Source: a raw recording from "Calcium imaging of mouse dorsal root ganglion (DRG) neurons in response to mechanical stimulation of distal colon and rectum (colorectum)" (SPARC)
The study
The authors keep mouse ganglia connected to the colorectum ex vivo, stimulate the gut mechanically (distension, mucosal shear) and then chemically, and map which sensory neurons respond and where they lie in the ganglia.

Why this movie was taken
It is one of many routine recordings collected across mice, ganglia and stimuli, not chosen for what it shows. It films a live L6 ganglion of a male mouse, 18 weeks, zymosan group, in widefield. VGLUT2 sensory neurons express GCaMP6f (brighter when calcium rises); only a small share of a ganglion's neurons serve the colon. Judging from the file name, the stimulus is probably graded distension (steps from 15 to 60 mmHg); onset times are not recorded. Top panel: fluorescence, reduced in size. Bottom panel: same field, aligned, each spot's rise over its baseline relative to its surroundings (black none, white 6%), lightly smoothed in space and time. It hides field-wide changes; focus shifts, movement, debris or dust can light it up. 175 frames cover about 35 s (timing taken from this mouse's other recordings), one kept in 12, so brief events can be missed. Scale not recorded.

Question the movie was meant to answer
Do any neurons in this ganglion change their calcium signal during the recording, and if so which, when and for how long?

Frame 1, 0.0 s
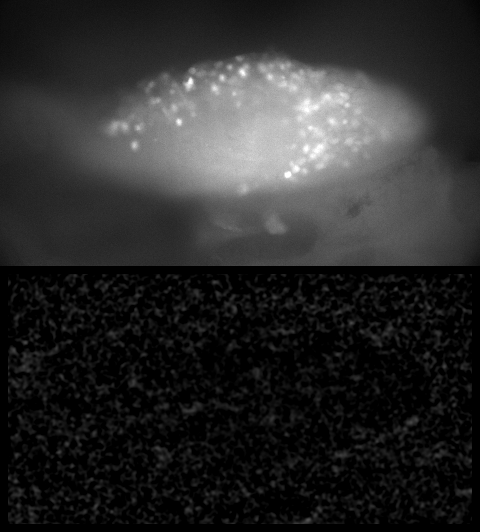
This L6 ganglion holds the cell bodies of sensory neurons whose axons run out to the periphery and back to the spinal cord. The somata crowd along one edge and toward one end of the ganglion, where many resolve as bright dots; the hazier middle is probably axon bundles plus neurons lying out of focus.

In colonic afferents generally, stretch of the gut wall opens mechanosensitive channels in the nerve endings, and spikes travel along the axon past the T-junction. Some invade the soma, where voltage-gated calcium channels open and calcium binds GCaMP6f. A soma's brightening therefore reports firing that began in the colon, and its decay lags behind the spikes because calcium must be cleared and the indicator must release it. Distension, if that is the stimulus, should recruit only the few neurons that innervate the colon; zymosan, used to inflame or sensitize the gut, might lower their thresholds.

At this moment the ganglion appears to be at rest. The bright somata show resting GCaMP6f signal, which varies with expression, basal calcium and depth, so brightness alone does not mean firing. The change map holds only faint mottling inside and outside the ganglion, with no soma-shaped rise, as expected from noise.

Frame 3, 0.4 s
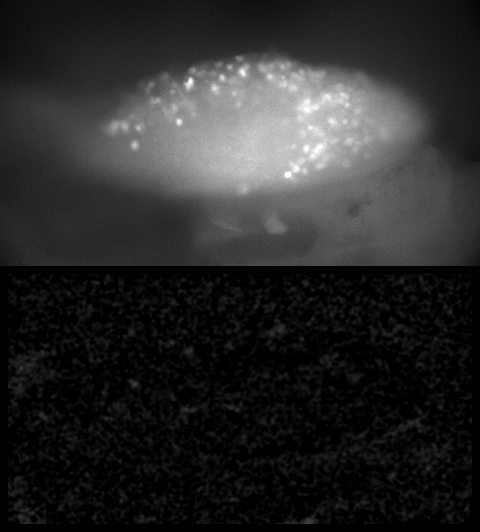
The ganglion is still at rest: over these 0.4 s no neuron shows a convincing calcium rise. The somata along the edge and in the dense cluster keep their resting GCaMP6f signal. The change map stays near its floor, and its mottling has dimmed slightly. One faint, roughly soma-sized patch near the sparse somata at the less crowded end lasts across the interval, but it barely exceeds its surroundings and smoothing links neighbouring frames, so I would not call it firing yet. A weak streak along the ganglion's lower border follows the tissue edge rather than any cell, which suggests slight movement.

GCaMP6f generally reports a spike burst within a few hundred milliseconds, so a strong volley invading an in-focus soma early in this interval should probably have begun to show. Single spikes, or firing in deep neurons, could still go undetected. With no onset time recorded, this silence cannot distinguish an unstretched colon from neurons that have not reached threshold.

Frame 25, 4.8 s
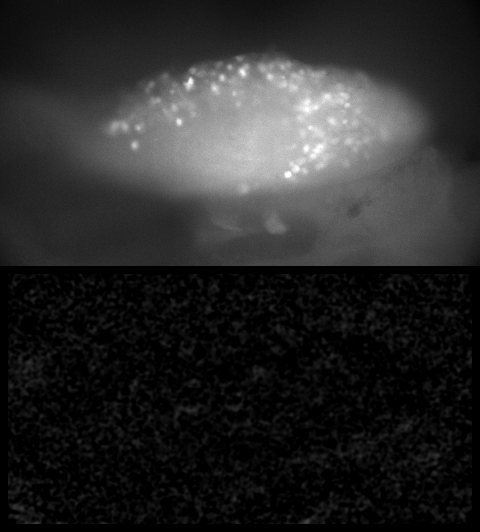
The ganglion stays quiet through these 4.4 s, with no soma showing a calcium rise that stands clear of the noise. The faint patch near the sparse somata is gone by 1.2 s, which supports reading it as noise more than the start of firing. One of the brightest edge somata shows a weak blotch that waxes and wanes from 0.2 s onward without ever decaying to rest. It has no transient of its own, so slight movement of a bright cell, or the way its local contrast is measured, explains it better than a few spikes. A faint arc persists in the hazy middle, where no soma is resolved, so it is probably not a neuron.

Sensory neurons in healthy ganglia generally fire little without input. Zymosan can provoke ongoing discharge in afferents, but no sustained or strong activity shows here in the in-focus cells. If the colon is already being stretched, its drive has not produced a detectable somatic calcium signal in this view.

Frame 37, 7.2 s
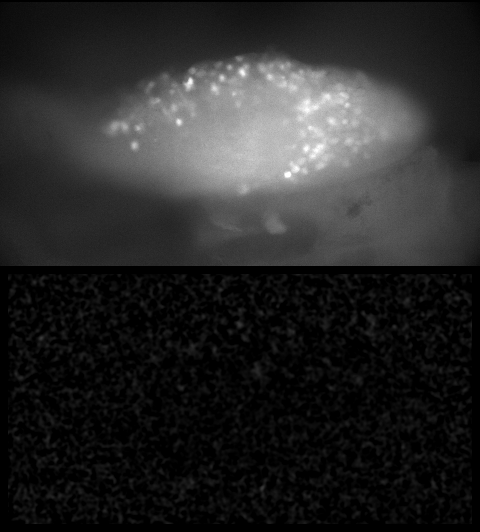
The ganglion is still at rest: no soma shows a calcium rise that stands clear of the noise, and the cells along the edge and in the dense cluster keep their resting GCaMP6f signal. The brightest edge soma keeps its weak, wavering blotch until about 6.6 s and then loses it, without the shape of a transient.

What changes is the light over the whole field. From about 7.0 s the ganglion, the neighbouring tissue and the empty bath all begin to darken together. The arc in the hazy middle, the broad haze beyond the sparse end and the streak along the neighbouring tissue, all present since the start, vanish at the same moment. Neurons cannot dim an empty bath, so these features belonged to the earlier lighting or position of the preparation and not to firing. The darkening could come from switching in the apparatus, perhaps even the onset of the stimulus, but one step cannot show that. If the colon is being stretched by now, its afferents are not yet producing detectable somatic calcium here.

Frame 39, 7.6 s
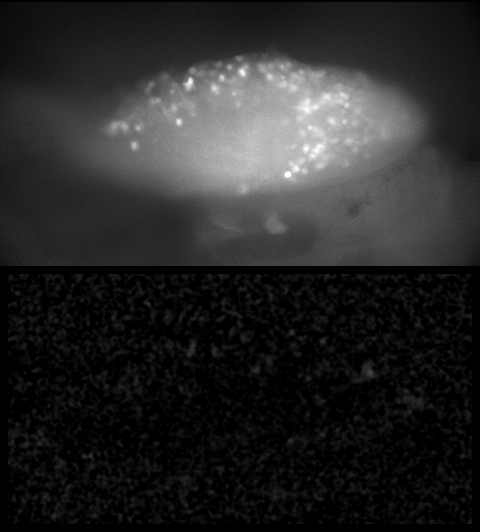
One spot at the outer fringe of the dense cluster may be starting a calcium rise, but the evidence is still weak. A patch about the size of a soma or a little larger appears there by 7.4 s and is more compact and brighter at 7.6 s, at roughly a quarter of the 6% scale. A neuron lying just out of focus, firing a few spikes, could produce this: calcium entering its soma would brighten GCaMP6f over a few hundred milliseconds and scatter would blur its outline.

The lighting is a serious alternative. The patch appears just as the whole field finishes darkening by a few percent, and the darkening is uneven: the ganglion's tip loses only about 1% while its middle loses about 3%. Places that dim least look raised against their surroundings, which probably accounts for the diffuse haze at the tip and may add to the patch and to the weak blotch on the brightest edge soma. A real transient should probably stay in place and then decay over a second or so. No resolved soma visibly brightens, so colonic recruitment remains unproven.

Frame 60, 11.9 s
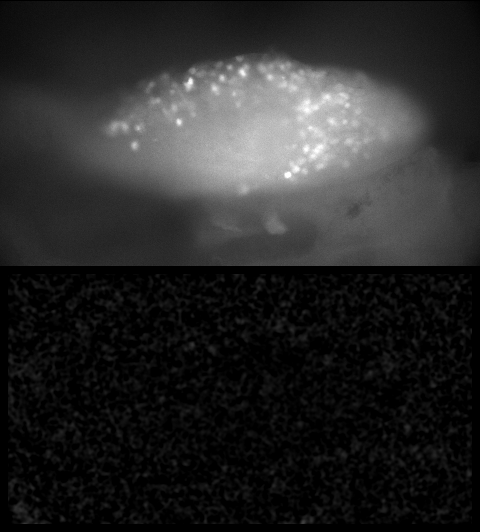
At least three neurons have now fired, all within about two seconds of the field darkening near 7.1 s. Beside the brightest soma, at the lower border of the ganglion, a compact spot absent at 8.0 s is near the top of the scale by 8.4 s, about 8% above rest. It halves by about 9.3 s and is down to about a quarter by 10.3 s, without moving. This fast rise and slower decay fit a short spike burst invading the soma, followed by calcium clearance and GCaMP6f release. Movement is unlikely, since the brighter neighbour shows no matching transient.

A neuron where the crowded edge meets the dense cluster loads more slowly, from about 8.6 s, reaches nearly half of full scale at 9.5 to 9.9 s and returns to rest by 11.9 s. A third neuron, near the upper edge on the tip side of the cluster, gives two brief, weaker transients at one site, near 8.3 and 10.8 s. The fringe patch peaks near 8.4 s and fades over some three seconds; it may be an out-of-focus neuron, although uneven dimming could contribute.

Activity this closely grouped hints at shared input, perhaps gut stretch. The field brightens again at about 11.8 s, as the edge neuron completes its recovery.

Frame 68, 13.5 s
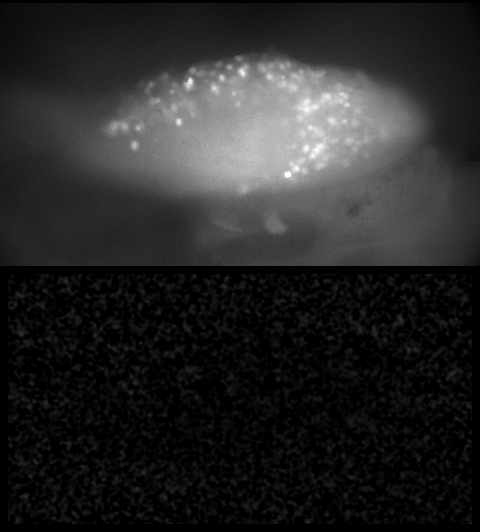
The ganglion has returned to rest, and none of the three neurons that responded between 8 and 11 s fires clearly again. Their sites sink to the level of the surrounding mottling, the lower-border neuron losing the last of its tail by about 13 s. The earlier activity therefore looks like brief bursts with complete calcium recovery.

This quiet coincides with a brighter field. From about 11.8 to 13.4 s the ganglion, the neighbouring tissue and the empty bath all return toward their earlier brightness, and the haze beyond the sparse end and the tissue streak come back with it; by 13.5 s the field has darkened again and they are gone. Because the bath changes too, these are not neuronal, and they do not need a large movement of the preparation. The darker period just ended lasted about 4.7 s and contained all the firing so far. If the light is switched or shadowed by the stimulus apparatus, the neurons fired during the stimulus and fell silent between stimuli, but one cycle cannot establish that; adaptation or a passing gut contraction would look the same.

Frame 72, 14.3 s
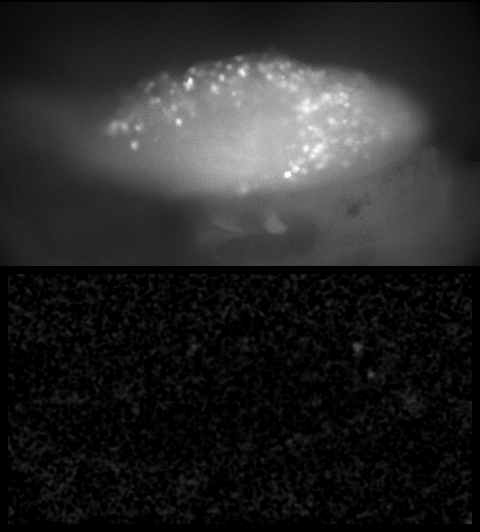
The upper-edge neuron that fired weakly near 8.3 and 10.8 s is probably firing again. Two compact, roughly soma-sized spots are barely hinted at by 13.9 s and are clearest at 14.3 s, at about a third of the 6% scale or a little less. The upper one lies exactly where the earlier transients appeared, and a few spikes invading that soma would give this rise over a few hundred milliseconds. Return to one site, in a cell-sized spot, is what a real neuron should do.

The lower spot sits on the fringe patch seen near 8 s and is less certain. It rises together with a diffuse haze at the ganglion's tip and a weak blotch on the brightest edge soma just after the field darkens at about 13.4 s, as all three did after the darkening at 7.1 s. Uneven dimming could produce that set without any calcium change, although a dim, out-of-focus neuron answering the same event remains possible. The neuron that fired strongly at 8.4 s shows no comparable response; only a faint spot lies at or beside its bright neighbour.

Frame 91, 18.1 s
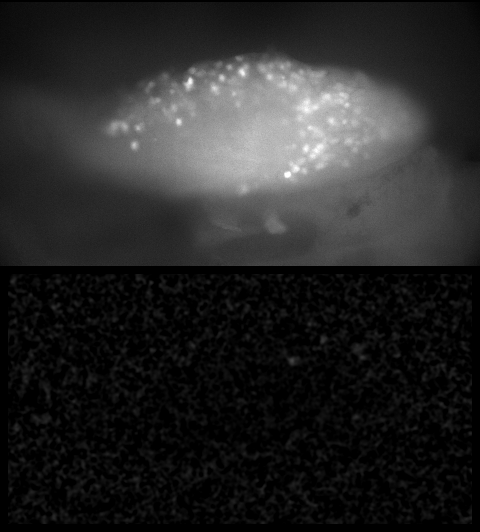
The upper-edge neuron keeps firing in short bursts, and a neighbour touching it joins for the first time. The first cell's transient peaks near 14.5 s and is gone by 15.5 s; further small ones peak near 16.7 and 17.6 s at the same site, each lasting about a second. Beside it a second compact spot rises at 16.9 to 17.1 s, stays near a quarter to a third of full scale and is dimming by 18.1 s. This staggered, repeated timing suggests separate spike trains in two adjacent somata more than one synchronous volley, and the fixed sites argue against movement.

The neuron where the crowded edge meets the dense cluster, which fired near 9.7 s, shows a faint rise from about 16 s. At the cluster's inner side another spot grows from 17.3 s, more slowly and diffusely, as an out-of-focus soma might. Both stay low on the scale and are still candidates in this interval. The lower fringe spot fades gradually. The tip haze thins over the same seconds, so it does not track the bursts. No cell fires as strongly as the lower-border neuron did at 8.4 s, and that neuron stays silent throughout this second darker period.

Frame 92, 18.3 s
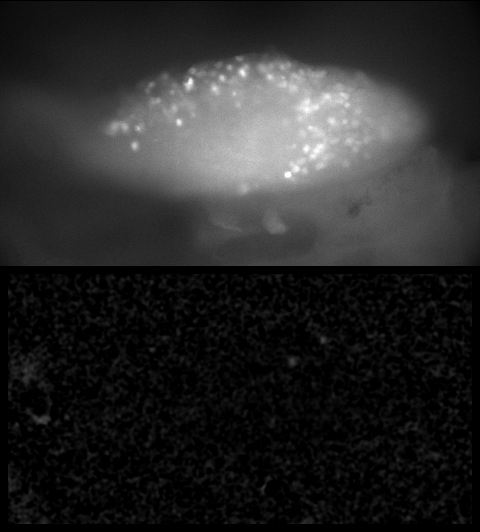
The field brightens again at about 18.2 s, while the dense cluster shows no abrupt new firing. Within 0.2 s the bath, neighbouring tissue and ganglion all gain light, the haze beyond the sparse end returns, and a curved arc appears beneath it where no soma is resolved, probably dust or an edge on the optics. The sequence now repeats: darker from about 7.1 to 11.8 s and from 13.4 to 18.2 s, with a brighter gap between. Darker periods of 4.7 and 4.8 s fit the five-second pressure steps, set by computer-controlled valves, described for such a preparation (PMC6513768). As a guess, each marks one distension step, though the recording carries no pressure trace.

On that reading the lower-border neuron answered the first step but not the second, while the upper-edge neuron fired in both. The upper-edge pair has sunk into the mottling. The inner-side spot and the one where the crowded edge meets the cluster hold in place, still low on the scale. Weak firing in two somata could do this, but smoothing alone can carry a spot across 0.2 s.

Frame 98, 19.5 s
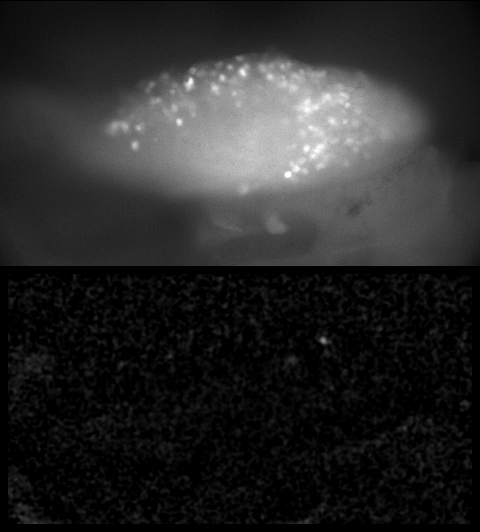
The neuron where the crowded edge meets the dense cluster is now firing, for the second time. It is the cell that loaded calcium near 9.7 s. The weak spot there strengthens in place from 18.1 s, reaches over half of full scale by 18.9 s and stays there to 19.5 s. What I left open at 18.3 s as possible smoothing was therefore probably the foot of this rise. It climbs over about a second, more slowly than the lower-border burst at 8.4 s, as expected if repeated spikes add calcium faster than the soma clears it.

The timing is informative: this rise comes in the brighter gap, just after the second darker period ended. If those periods are distension steps, the cell is firing during or after release of pressure, so its drive is not simply the stretch itself; a delayed gut contraction or ongoing discharge could also explain it. A brief streak beside the spot around 18.5 s hints at slight edge movement, but it fades while the spot stays bright, and the field's light is steady from 18.5 s. The inner-side candidate fades after 18.7 s, so the two do not share one time course. The other resolved somata stay at rest.

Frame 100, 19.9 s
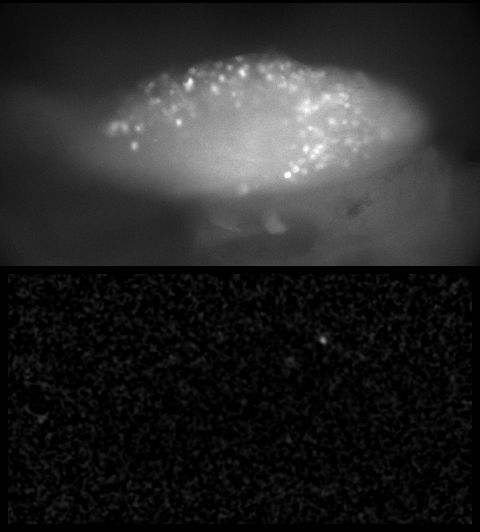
The neuron where the crowded edge meets the dense cluster keeps its calcium raised. Its spot stays compact and in place, at about the same level from 19.5 to 19.9 s, so the rise has levelled off and no decay is evident yet. Calcium entry and clearance may be roughly balanced, as continued spiking would produce. A burst that has just ended could look the same for 0.4 s, given slow release of calcium by GCaMP6f and the smoothing.

The whole field darkens again at about 19.8 s, and the haze beyond the sparse end and the streak along the neighbouring tissue fade with it while the spot holds. A soma that ignores the change in light is reporting its own calcium. A small arc left outside the ganglion at 19.9 s lies where no soma is resolved, so dust or residual movement is likelier than firing.

At the cluster's inner side, a faint, diffuse patch remains too weak to call a response. No other soma joins in this interval, so if a third distension step has begun, it has not yet recruited further visible cells.

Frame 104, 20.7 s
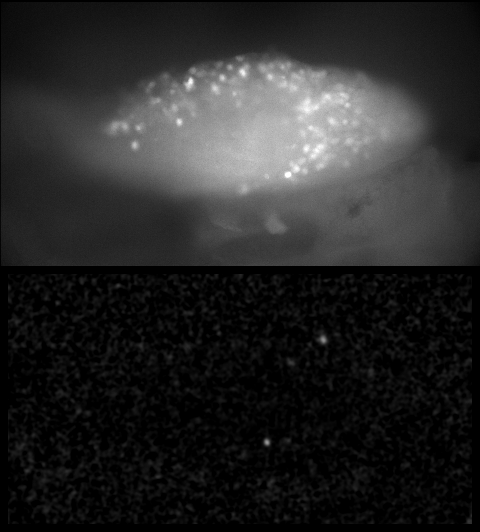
The neuron beside the brightest soma, at the ganglion's lower border, has fired again about 12 s after its first burst. Its spot is barely hinted at by 20.5 s and is compact and over half of full scale at 20.7 s, and a small dot now stands out there in the fluorescence itself, where none was evident at 19.9 s. A rise within about 0.2 s fits a brief spike volley invading the soma. The bright neighbour shows no matching change, which argues against movement. The burst comes just under a second after the field darkened at 19.8 s, close to the delay of the first burst after the darkening at 7.1 s, which hints at a common trigger, although this cell skipped the darker period between.

The neuron where the crowded edge meets the dense cluster holds its calcium near the same level, now for nearly two seconds, which makes continued spiking likelier than one finished burst. The upper-edge neuron gives another small transient from 20.1 to 20.5 s, at the site of its earlier ones, with a faint rise at the fringe below it. Three cells with different onsets and time courses argue against a single synchronous volley. The inner-side patch stays weak.

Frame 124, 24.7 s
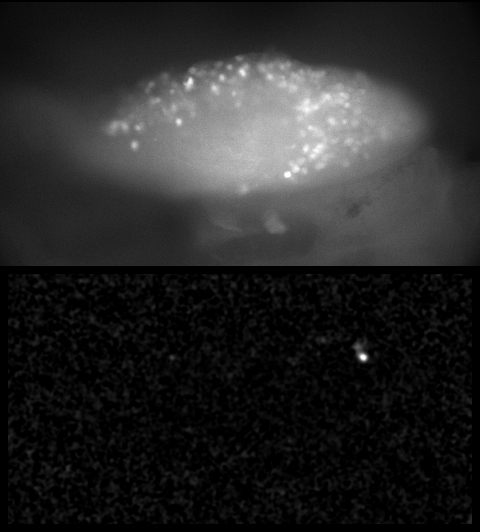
The two adjacent neurons near the upper edge, on the tip side of the dense cluster, now become strongly active in sequence, after the small bursts both gave earlier. The first rises from 21.7 s, is clear by 22.1 s, and rises and falls in overlapping small peaks through 24.3 s, as renewed spikes would make it. Its neighbour emerges by 23.1 s and climbs to the top of the scale by 24.3 s. This build-up over more than a second fits repeated spikes adding calcium faster than the soma clears it. Both are visible together at fixed sites, so this is not one cell shifting, and the field's light is steady until about 24.7 s.

The two other responders recover. The lower-border neuron fades to under half by 22.1 s, like its first burst. The one at the crowded edge sags after 21 s, climbs again to a second peak near 23.5 s, then falls to near rest between 24.1 and 24.9 s. Its calcium therefore stayed up for about five seconds and fell within one, which suggests spiking that continued until about 24 s.

Such staggered recruitment could reflect different thresholds or adaptation during one step of gut stretch, though independent ongoing discharge remains possible.

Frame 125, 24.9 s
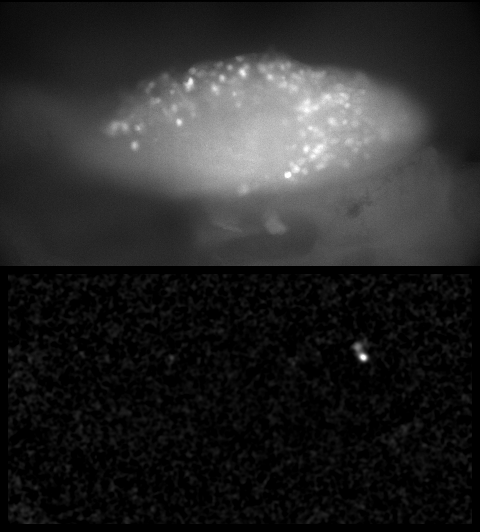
The first of the two adjacent neurons near the upper edge may be firing again while its neighbour keeps its calcium high. The first cell's spot, which had dimmed by 24.7 s, is brighter and rounder at 24.9 s, at the same site and about half of full scale. A few fresh spikes could add calcium before the earlier load was fully cleared, as its repeated small peaks have done so far. Light scattered from the neighbour is a weaker explanation, since that cell did not visibly brighten and the two peaks are now more distinct. The field as a whole brightens at this moment too, but the same change at about 11.8 and 18.2 s lit no spot at this site. A rise over 0.2 s remains provisional until it persists.

The neighbour stays at full scale with no sign of decay, so it is probably still spiking or has only just stopped; at the top of the scale, a further rise would be hard to see. No other soma joins clearly, so activity remains confined to this pair, and nothing here shows whether they share an input from the gut.

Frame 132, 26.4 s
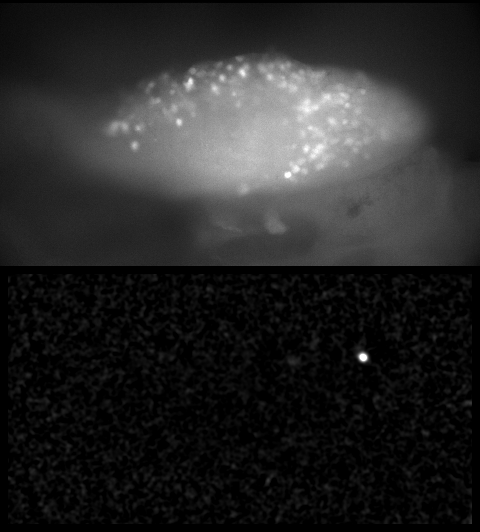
The two adjacent neurons near the upper edge now part ways: one recovers while the other loads still more calcium. The first cell's spot peaks at 25.1 s, then fades almost to the surrounding level by 26.4 s, so its renewed firing was brief and clearance soon won. Its neighbour, already at the map's ceiling, becomes broader, and its soma, now a distinct dot in the fluorescence, brightens from about 10% above rest at 25 s to about 17% by 26.4 s. More than three seconds after it emerged there is no decay, which makes continued spiking likelier than the just-finished burst I left open. Opposite trends in touching spots also confirm two separate cells.

The brighter state of the field, with haze beyond the sparse end and the neighbouring tissue streak, lasts from about 24.8 to 26.2 s. If it marks the gap between distension steps, the active neuron goes on loading calcium without concurrent stretch, while its partner and the edge neuron quieten. Sustained discharge outlasting its stimulus, or firing independent of it, would both fit. A faint patch at the cluster's inner side begins to return by 26 s and remains doubtful.

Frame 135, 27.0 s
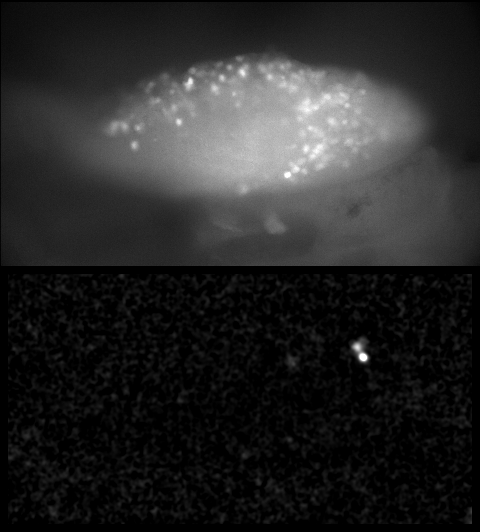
The first cell of the upper-edge pair is firing again beside the sustained responder. Its signal is weak at 26.6 s, then climbs to well over half of full scale by 27.0 s, as expected when a spike burst drives calcium into the soma faster than it can be cleared. The spot lies where this cell's earlier transients appeared, so a third neuron is not needed to explain it. A fainter lobe on its far side could be another, deeper soma or scattered light.

The sustained responder still saturates the map, so its calcium remains high, but any further rise or early decay is hidden. Its unchanged outline and position argue against movement as the source of the new signal.

The field darkens for the fourth time at about 26.2 s, and the new rise begins within about 0.4 s of it. This is already the cell's strongest response so far, as would be expected of a stretch-sensitive afferent if each darker period is a higher pressure step, but that link is a guess. Weak tip haze returns with the darkening, as before. The inner-side patch strengthens slightly too, so it stays doubtful.

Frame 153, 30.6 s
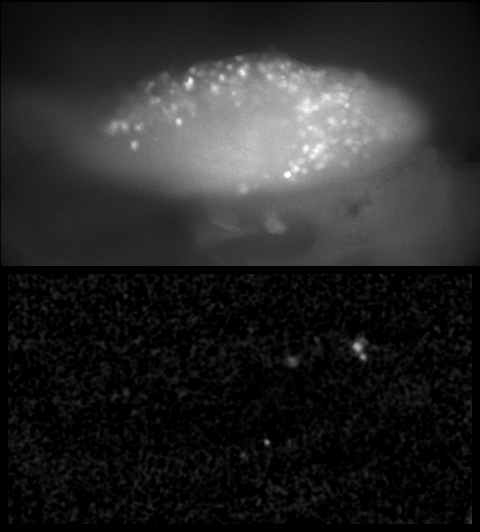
Both active neurons near the upper edge are now clearing calcium, while the lower-border neuron fires a third time. The reactivated cell reaches the top of the scale by 27.6 s and starts to dim after 28.2 s. Its neighbour stays saturated until 29.4 s, then falls below its partner by 30.6 s. That late drop suggests its spiking has stopped after at least five seconds of raised calcium, though saturation could have hidden an earlier start. The reactivated cell's slower decline could reflect a few continuing spikes or slower clearance.

The lower-border neuron, silent at 29.4 s, shows a compact rise at 30.0 s that is already fading at 30.6 s, another brief burst about nine to ten seconds after its last. Repeated phasic bursts here, against prolonged loading in the pair, suggest different firing patterns or inputs.

The inner-side patch has held its place for over three seconds, making a weakly active, out-of-focus neuron likelier than I allowed, though faint tip haze persists too.

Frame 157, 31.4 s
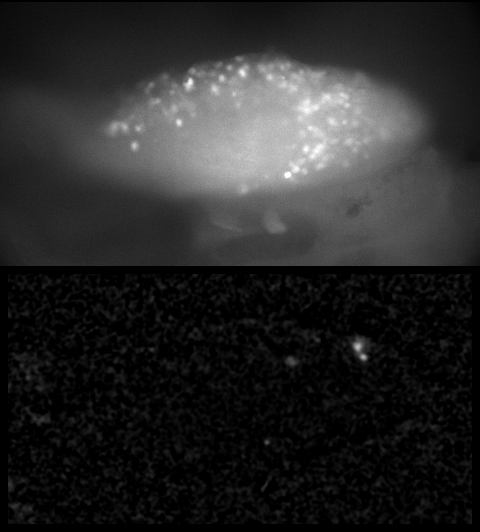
The two active neurons near the upper edge have stopped clearing calcium and may be firing a little again. The sustained responder falls to its lowest level near 30.8 s, only about 3% above rest against 17 to 19% before, so it had nearly recovered. It then turns upward before the field's light changes, which a few fresh spikes would explain. Its partner dims until about 31.0 s and is brighter by 31.4 s than at 30.6 s. That rise coincides with the whole field brightening at about 31.3 s, together with the haze beyond the sparse end and the neighbouring tissue streak, so the lighting or a small shift could exaggerate it.

This ends the fourth darker period, which again lasted about five seconds. Four periods of that length match the four pressure steps, 15 to 60 mmHg for five seconds each, used in such a preparation (PMC6513768), so the distension series has probably just finished.

The lower-border neuron's third burst is ending: its spot fades in place to about a third of full scale by 31.4 s, again as expected for brief firing followed by clearance. The inner-side patch dims only slightly while the tip haze disappears, which strengthens the case for a weakly active, out-of-focus neuron.

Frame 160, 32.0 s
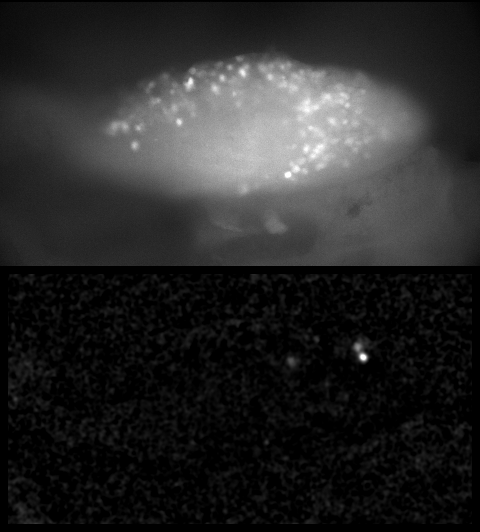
The sustained responder near the upper edge has resumed firing, while the reactivated cell beside it clears its calcium. The responder's compact spot climbs in place from about two-thirds of full scale at 31.4 s to saturation by 31.8 to 32.0 s, so the slight rise I left open was the start of a new spike volley. My inference at 30.6 s that its spiking had stopped holds for a pause of about a second or two. Fresh calcium entry on top of an uncleared remainder would give this quick return to the ceiling.

Its partner brightens briefly to 31.6 s, then dims to about half of full scale, as clearance outpaces any remaining entry. Opposite trends in touching somata are hard to explain by the field's light, which is steady after 31.4 s. The two cells probably follow separate spike trains. If the last darker period was the final distension step, this volley comes after it has ended, so rebound discharge on release, a gut contraction or ongoing firing explains it better than stretch itself.

The lower-border neuron has nearly recovered. The inner-side patch persists weakly, still only a candidate.

